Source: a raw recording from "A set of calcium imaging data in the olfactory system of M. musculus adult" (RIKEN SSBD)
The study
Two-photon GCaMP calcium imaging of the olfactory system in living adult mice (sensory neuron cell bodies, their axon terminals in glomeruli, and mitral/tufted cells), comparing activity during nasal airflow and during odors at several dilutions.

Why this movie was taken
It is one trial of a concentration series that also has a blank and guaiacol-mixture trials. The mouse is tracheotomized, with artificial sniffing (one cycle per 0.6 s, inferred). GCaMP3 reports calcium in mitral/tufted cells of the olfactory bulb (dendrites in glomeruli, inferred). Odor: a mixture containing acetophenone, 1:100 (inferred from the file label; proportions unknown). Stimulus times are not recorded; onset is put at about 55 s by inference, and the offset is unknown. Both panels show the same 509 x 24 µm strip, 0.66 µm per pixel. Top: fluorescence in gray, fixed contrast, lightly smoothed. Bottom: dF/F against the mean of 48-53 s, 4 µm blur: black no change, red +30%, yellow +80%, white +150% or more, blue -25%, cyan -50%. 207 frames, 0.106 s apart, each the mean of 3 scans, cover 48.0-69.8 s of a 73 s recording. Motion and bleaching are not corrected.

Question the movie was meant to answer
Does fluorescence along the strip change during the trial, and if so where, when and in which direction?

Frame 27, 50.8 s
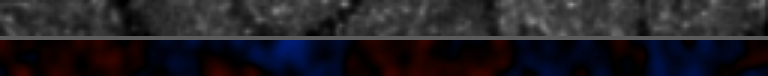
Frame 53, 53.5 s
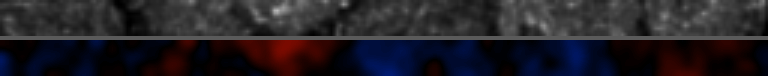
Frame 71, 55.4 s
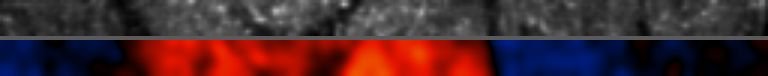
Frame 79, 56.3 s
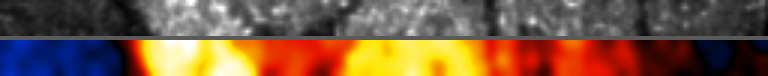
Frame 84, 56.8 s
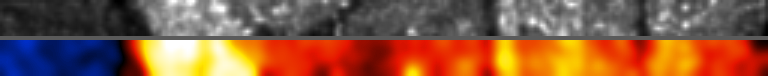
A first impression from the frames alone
The middle channel returns from suppression at the opposite sniff phase. Seen in the measured traces in the notes: before odor the middle pulses with the far end and against the bright-process part. After 67 s it pulses with the bright-process part and against the far end, while those two keep their mutual opposition. The contact sheets agree: at 51.7-53.0 s the middle is low when the bright-process part is high, and at 67.9 s it is raised with it. No such change was found in the blank. Inference: odor leaves a half-cycle shift in the sniff timing of one channel, through altered sensory latency, altered local inhibition, or a change from airflow-driven excitation to airflow-driven inhibition with rebound.

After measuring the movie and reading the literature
Odor flips one glomerulus to opposite sniff phase
In the one acetophenone-mixture trial available, a patch of smell-relay tissue that had gone silent resumed pulsing with the sniff rhythm about half a cycle away from its old beat, whereas after three guaiacol-mixture trials it came back on the old beat and in one blank it never moved.

What cannot be tested comes first: one acetophenone trial was available, with no airflow trace and no sensory-terminal imaging. The effect is one glomerulus in one of one trial, so odor specificity and mechanism are inference.

Each glomerulus in this strip pulses with the artificial sniff (about 1.67 Hz) without odor, each at its own point in the cycle. Before odor, the middle glomerulus D beats with the far-left glomerulus A and against the bright-process glomerulus C. Odor drives one large transient in D, then silence. When D resumes it beats against A and with C, while A and C stay opposed. Cycle by cycle, D agrees with A in 11 of 11 blocks before and 0 of 7 after; in each of three guaiacol trials and the blank it agrees in 11 of 11 and 7 of 7. The shift relative to A is -5 to -170 degrees, against a few degrees of variation before odor and up to 23 in the blank. The first reader's observation is confirmed.

It is not an optical artefact: every block of D reverses, sniff-locked motion is tiny and unchanged, and silent D receives less than a tenth of its later amplitude from bright neighbours. Averaging three scans cannot invert this rhythm; aliasing of a faster rhythm would need the raw scans to exclude.

Guaiacol silences D too, yet D returns within 5 degrees of its old phase, so suppression alone does not reverse it. The reader's 'one channel' is too narrow: E moves 70-80 degrees after every odor, and C moves after guaiacol, starting near its odor-driven phase and sliding back, like residual odor or slow recovery.

I favour a balance account (about 45%): opposed airflow-locked influences reach D and the usually hidden one dominates after acetophenone. Glomerulus B, with near-opposite resting phases between movies, is weak support, because its structure matches least well between movies. Residual acetophenone is the main rival (about 30%). Evidence against my account: pulse shape looks moved rather than inverted, though noisily, and the crossing itself is unresolved, one early low-amplitude window reading +108 degrees. From 66 s the phase is steady within about 16 degrees; recovery is not seen.

The record has no paper text. The probable source, Iwata et al. 2017, appears only in reference lists and may plot this trial. Nearest opened, PMC8059884, shows odor-specific timing and suppression in M/T input; what is left as new is the reversed resting rhythm after odor. Decisive tests: other acetophenone dilutions, the recording's last seconds, and terminal imaging with airflow.

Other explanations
1. Residual acetophenone drives D at an odor-specific phase, about 30%. For: C does this after guaiacol, starting near its odor-driven phase (+116 to +131 deg during odor) and sliding back, +119 to +79 in the 1:900 trial. Against: D's phase holds over 66-69.9 s while its amplitude grows, and C in the same trial is nearly at baseline (+21 to +1). D has no measurable rhythm during odor, so its odor phase is unknown.
2. Latency change of D's excitatory input (0.27 s earlier or 0.33 s later), about 15%. For: preserved pulse shape, weakly; E's +70 to +80 deg shift after every odor shows that sizeable timing changes occur. Against: closeness to half a cycle would be a coincidence.
3. Spontaneous change of a glomerulus's phase unrelated to this odor, about 7%. For: B differs between blank and odor movies, and only one acetophenone trial exists. Against: D relative to A is -6 to +9 deg before odor in 5 of 5 movies, and the change happens across the odor within one trial.
4. Motion, bleed or processing, about 3%. Block map, motion measurement and silent-period control speak against it. Averaging 3 scans into 0.106 s gives 5.6 samples per cycle and cannot invert a 1.67 Hz signal; measurements used the gray panel, so dF/F normalisation is not involved. Aliasing of a faster rhythm such as heartbeat cannot be ruled out without the 28 Hz scans, but A and C hold their phase at the same frequency.

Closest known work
Nearest opened: PMC8059884 (passages read): glomerulus- and odorant-specific inhalation-linked timing, adapting and suppressive glutamate drive onto M/T cells, M/T suppression nearly always matched by reduced glutamate input. Same: M/T dendritic timing and suppression. New here: a post-odor return near half a cycle off the pre-odor rhythm, not in the passages read.
PMC7378796 (passages read): sniff-locking phases of sensory and M/T neurons across brain states; no odor aftereffect on phase in the passages read.
PMC3610170 (passages read): glomerular M/T calcium predicted by sniff timing; offset responses with sniff bursts. Here the rhythm frequency is constant.
PMC4672005 (passages read): M/T latency changes with concentration and adaptation, within odor.
PMC3432043 (opened, almost nothing matched): respiration-related membrane oscillations.
PMC7335155 (abstract opening only): antagonism in sensory neurons; mechanism lead.
Iwata et al. 2017: not opened, title and citing sentences only.

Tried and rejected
Motion; bleed from neighbours; assumed sniff frequency or detrending; a global airflow phase slip (A, B, C within 7 deg); a generic result of suppression (3 of 3 guaiacol trials return in phase). Withdrawn from my first draft: the claim that D reverses at once without rotating, because the earliest windows (64.6-65.3 s) are at bleed level and one reads +108 deg. Inconclusive: second-harmonic test of inversion versus delay; deconvolved onset drive in D, which resembles the blank's.

